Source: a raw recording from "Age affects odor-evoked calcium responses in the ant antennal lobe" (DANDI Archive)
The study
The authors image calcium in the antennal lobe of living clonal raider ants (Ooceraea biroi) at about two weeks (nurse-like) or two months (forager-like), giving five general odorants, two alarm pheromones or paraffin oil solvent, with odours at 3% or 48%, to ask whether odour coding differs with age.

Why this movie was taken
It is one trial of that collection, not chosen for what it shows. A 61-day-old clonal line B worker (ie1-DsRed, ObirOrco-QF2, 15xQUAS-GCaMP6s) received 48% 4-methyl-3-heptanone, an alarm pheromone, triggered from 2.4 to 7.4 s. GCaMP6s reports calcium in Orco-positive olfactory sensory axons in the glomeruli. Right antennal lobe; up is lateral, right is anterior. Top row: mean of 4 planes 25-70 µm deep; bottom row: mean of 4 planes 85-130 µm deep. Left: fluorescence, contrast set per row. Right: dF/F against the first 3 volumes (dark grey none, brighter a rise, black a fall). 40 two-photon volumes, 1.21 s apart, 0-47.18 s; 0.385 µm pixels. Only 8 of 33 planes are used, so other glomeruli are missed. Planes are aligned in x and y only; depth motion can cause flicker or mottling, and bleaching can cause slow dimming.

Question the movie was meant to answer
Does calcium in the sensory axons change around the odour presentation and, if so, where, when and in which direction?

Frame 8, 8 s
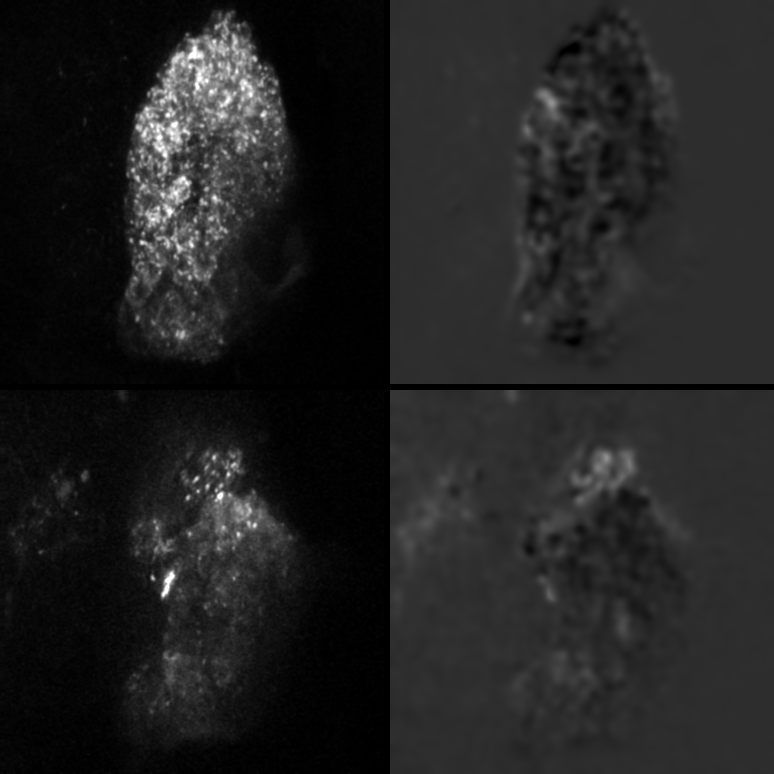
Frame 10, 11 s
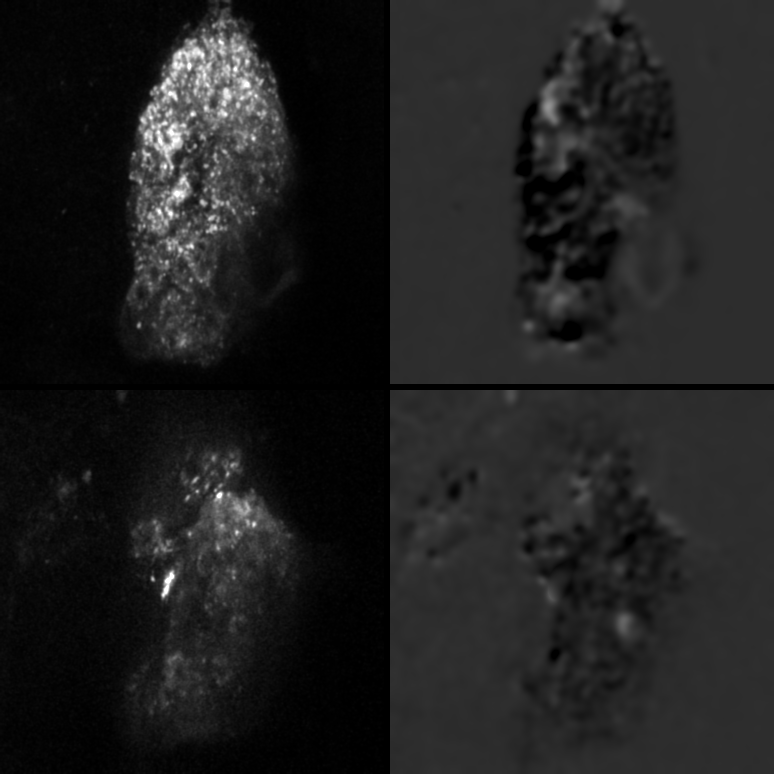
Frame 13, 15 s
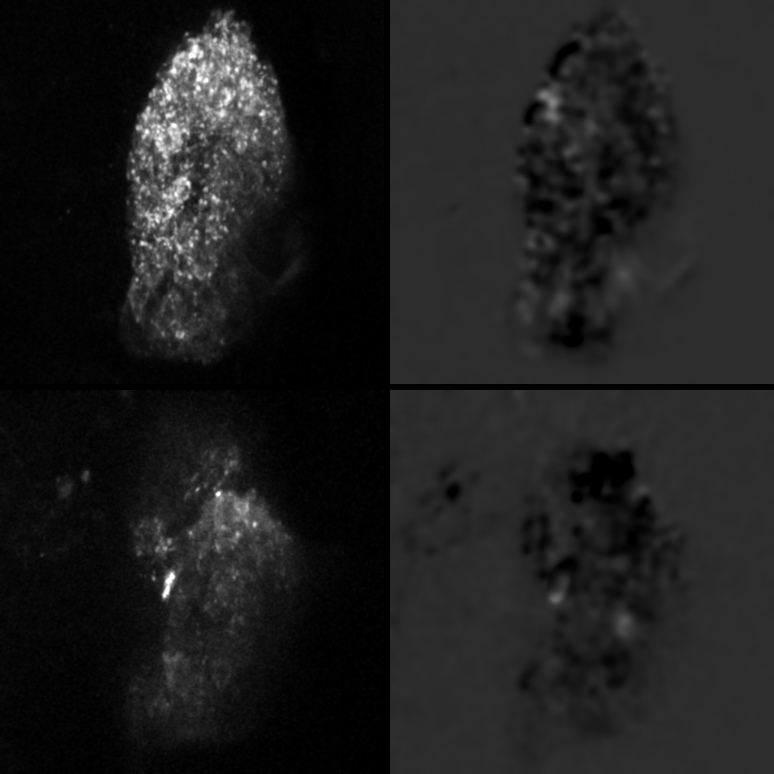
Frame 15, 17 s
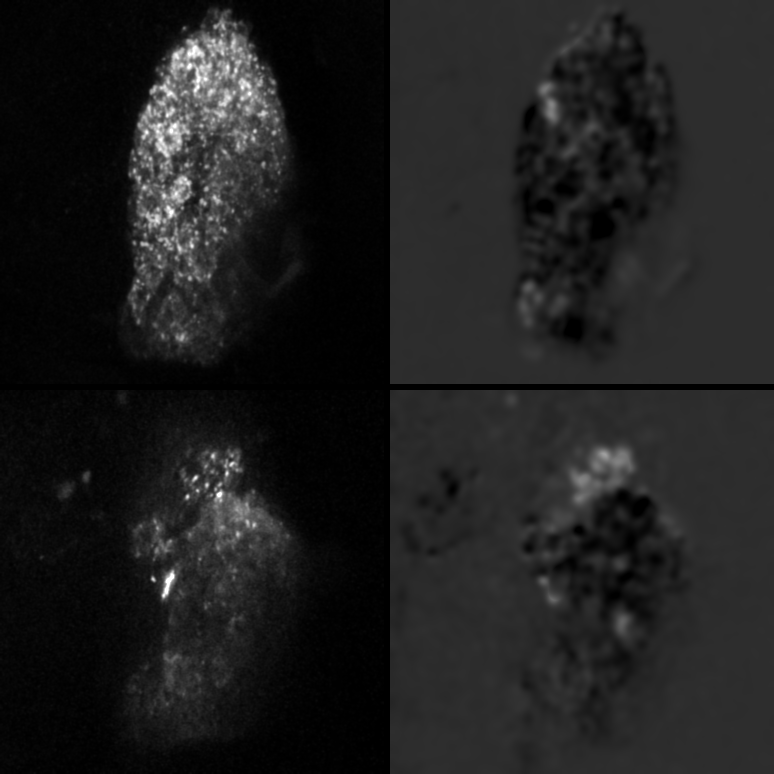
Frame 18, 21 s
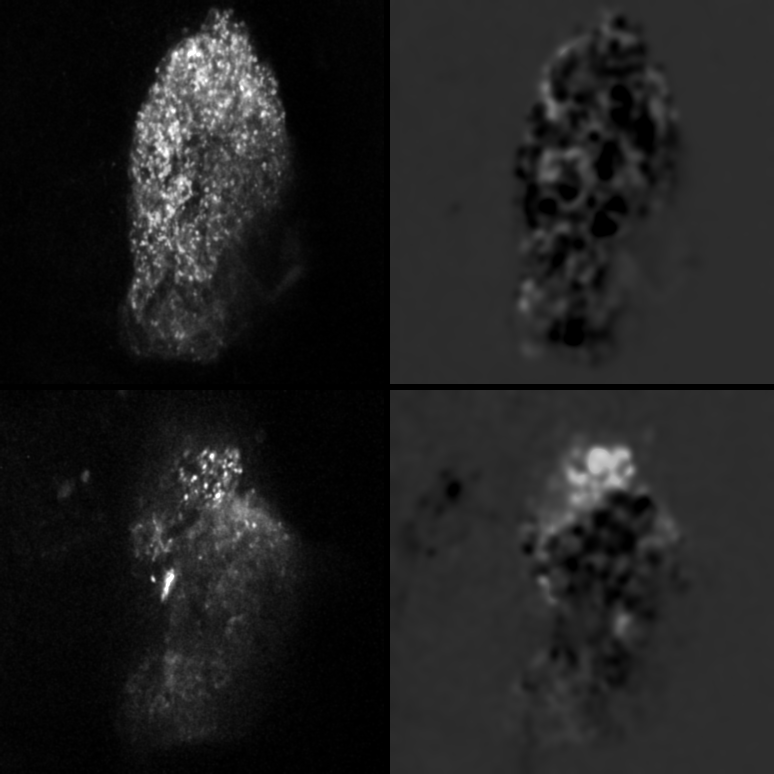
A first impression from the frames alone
One small glomerulus holds its pheromone response more than 20 s beyond the odour pulse, through several brain shifts. Seen: the spot is flat through 7 s, rises at 8 s, plateaus at about 70-80% above the surrounding neuropil from about 11 to 23 s, and declines slowly by 35-39 s. It does not follow the lateral deep patch's swings at 15-17 or 23-24 s. Earlier notes record the same rise in this ant's second pheromone trial and none with ethanol. Known: GCaMP6s decay takes seconds or less, so the indicator alone should not give a plateau this flat. Inference: the axons may keep firing because odour lingers or a receptor deactivates slowly, or presynaptic calcium may be retained. A long-lasting alarm channel could keep the ant alarmed after the odour has gone. This could be important for comparing ages if only peak dF/F is scored.

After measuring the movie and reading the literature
Alarm-scent signal in ant brain outlasts the puff
After a 5-second puff of alarm scent, a small spot in one ant's smell centre stayed bright for about 20 seconds more in both of two trials, along with at least three other spots, and lingering scent is the likeliest but untested cause.

Three tests that would settle the cause could not be run: odour measured at the antenna, solvent trials, and three-dimensional registration. The cause of the persistence is therefore untested.

The observation itself holds, in one ant. In this 61-day-old worker a small deep spot brightens between 7.3 and 8.5 s after 48% 4-methyl-3-heptanone, stays about 40-50% above its own baseline to 24 s, and falls to half its plateau near 32 s. None of 860 brightness-matched positions has as large a plateau. The place chosen independently in trial 2, moved by image registration, lands on the same spot and gives the same result, while the registered ethanol position stays near zero. So it is present in 2 of 2 pheromone trials and 0 of 1 ethanol trial.

It is not one glomerulus. Four places chosen in trial 2 respond beyond the pulse in both trials; two of them are less distinctive against background in trial 1. Repetition in other ants is not established. Onset-only selection with a motion filter left one persistent spot in ant 2 and one non-persistent in ant 3. Motion can imitate persistence: all 18 onset-selected ethanol spots looked persistent and none passed the filter. The deep spot does pass (R2 0.01). Its steep fall at 33-37 s coincides with the brain resettling, and four planes are averaged, so the decay time is approximate.

I favour odour outlasting the valve command, at about 60%. Several spots persist together, onset is late, the paper's peak window is frames 9-14, and a moth study traced sustained pheromone responses to odour stuck to tubing. Against this, decay differs between spots in both trials, from 20.6 and 31.5 s in the fastest to about 40 s or beyond recording in the slowest. Unequal sensitivity could explain that, but so could slow receptors or retained presynaptic calcium, which I put at about 25%. An earlier supporting spot, (103,161), failed to repeat in trial 2 and is withdrawn. Indicator decay alone is too fast (established knowledge).

The nearest paper opened is the source. Its text, as read, does not say that pheromone responses outlast the pulse, but its Fig. 3B-C caption describes time series that probably show it, and focal glomeruli were scored by area under the curve over frames 6-40. The worry about peak-only scoring does not apply there. Prolonged responses are known in fly receptor neurons and axons, and the earlier imaging paper on this ant could not be opened. What remains new is small: a measured, spot-dependent decay in one ant, cause unknown.

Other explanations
1. Persistent receptor or axonal activity, or retained presynaptic calcium, after the odour has gone: about 25%. FOR: plateau rather than simple decay; glomerulus-specific decay in both trials; residual moth activity up to 15 min with a low-adsorption device. AGAINST: not separated from odour at the receptor by any measurement here; several spots persist together.
2. Airflow or other non-odour trial effect: about 7%. AGAINST: ethanol, through the same olfactometer, gave nothing at this spot. No solvent trial to exclude it fully.
3. Depth motion or bleaching creating the whole signal: about 5%. FOR: motion can mimic persistence in these movies: 18 of 18 onset-selected spots in the ethanol movie stayed 'persistent', and none survived the low-motion filter. The fall at 33-37 s coincides with brain resettling. AGAINST: this spot shares almost nothing with the two main motion components (R2 0.01), none of 860 null positions matches it, and it repeats at the registered place.
4. GCaMP6s kinetics or saturation alone: about 3%; too fast on established knowledge.

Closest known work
Nearest opened: PMC11265976 (source). Same ants, odour and axonal calcium; captions describe time series, and AUC covers frames 6-40. Differs in that the text read does not discuss pheromone persistence. What is left as new is only a measured decay in one ant, differing between glomeruli, with no identified cause.
PMC11449909 (passages read): moth pheromone receptor neurons; sustained responses attributed to odour adsorbed on tubing, with some residual long activity of likely physiological origin; differs in species and in using spikes.
PMC5960692 (passages read): Drosophila receptor axons; prolonged category median 27%, but most positive responses fell quickly and reached baseline within the 20 s recording; near-rectangular pulse measured.
PMC4994068 (passages read): high odour intensity gives sustained firing in Drosophila receptor neurons; lingering odour versus intracellular cascades left open, as here.
PMC3499765 (passages read): receptor type sets kinetics; no comparable persistence in passages read.
PMC9941220 (passages read): identifies the pheromone and behaviour; no neural time course in passages read.
The earlier clonal raider ant imaging paper (tried as PMC10334690, an id from memory) is not in the open collection and may already show this.

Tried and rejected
One-glomerulus claim: rejected, four spots repeat. My first shared-driver argument from (103,161): withdrawn, no response at its registered place in trial 2. Repeat in all three ants: withdrawn, because those spots were selected by plateau; ant 3's two deep spots correlate with motion components (0.70 and -0.92), 24 of 376 null positions match the second, and ant 2's spot (89,153) correlates at -0.69. Trial 2's version of spot A also correlates -0.83 with a minor motion component (5% of variance), probably because that component shares its slow time course. Fast general-odorant response as timing control: none usable; ethanol outliers follow motion, isopropanol signals lie on a moving edge. First registration script failed on a library argument and was rerun. PROJECTION: each row averages 4 planes 15 µm apart, aligned only in x and y. Averaging can dilute a small glomerulus and let depth shifts alter its amplitude and decay time; it is unlikely to make a step at the same registered place in two trials. The 47 s excerpt is the full trial.

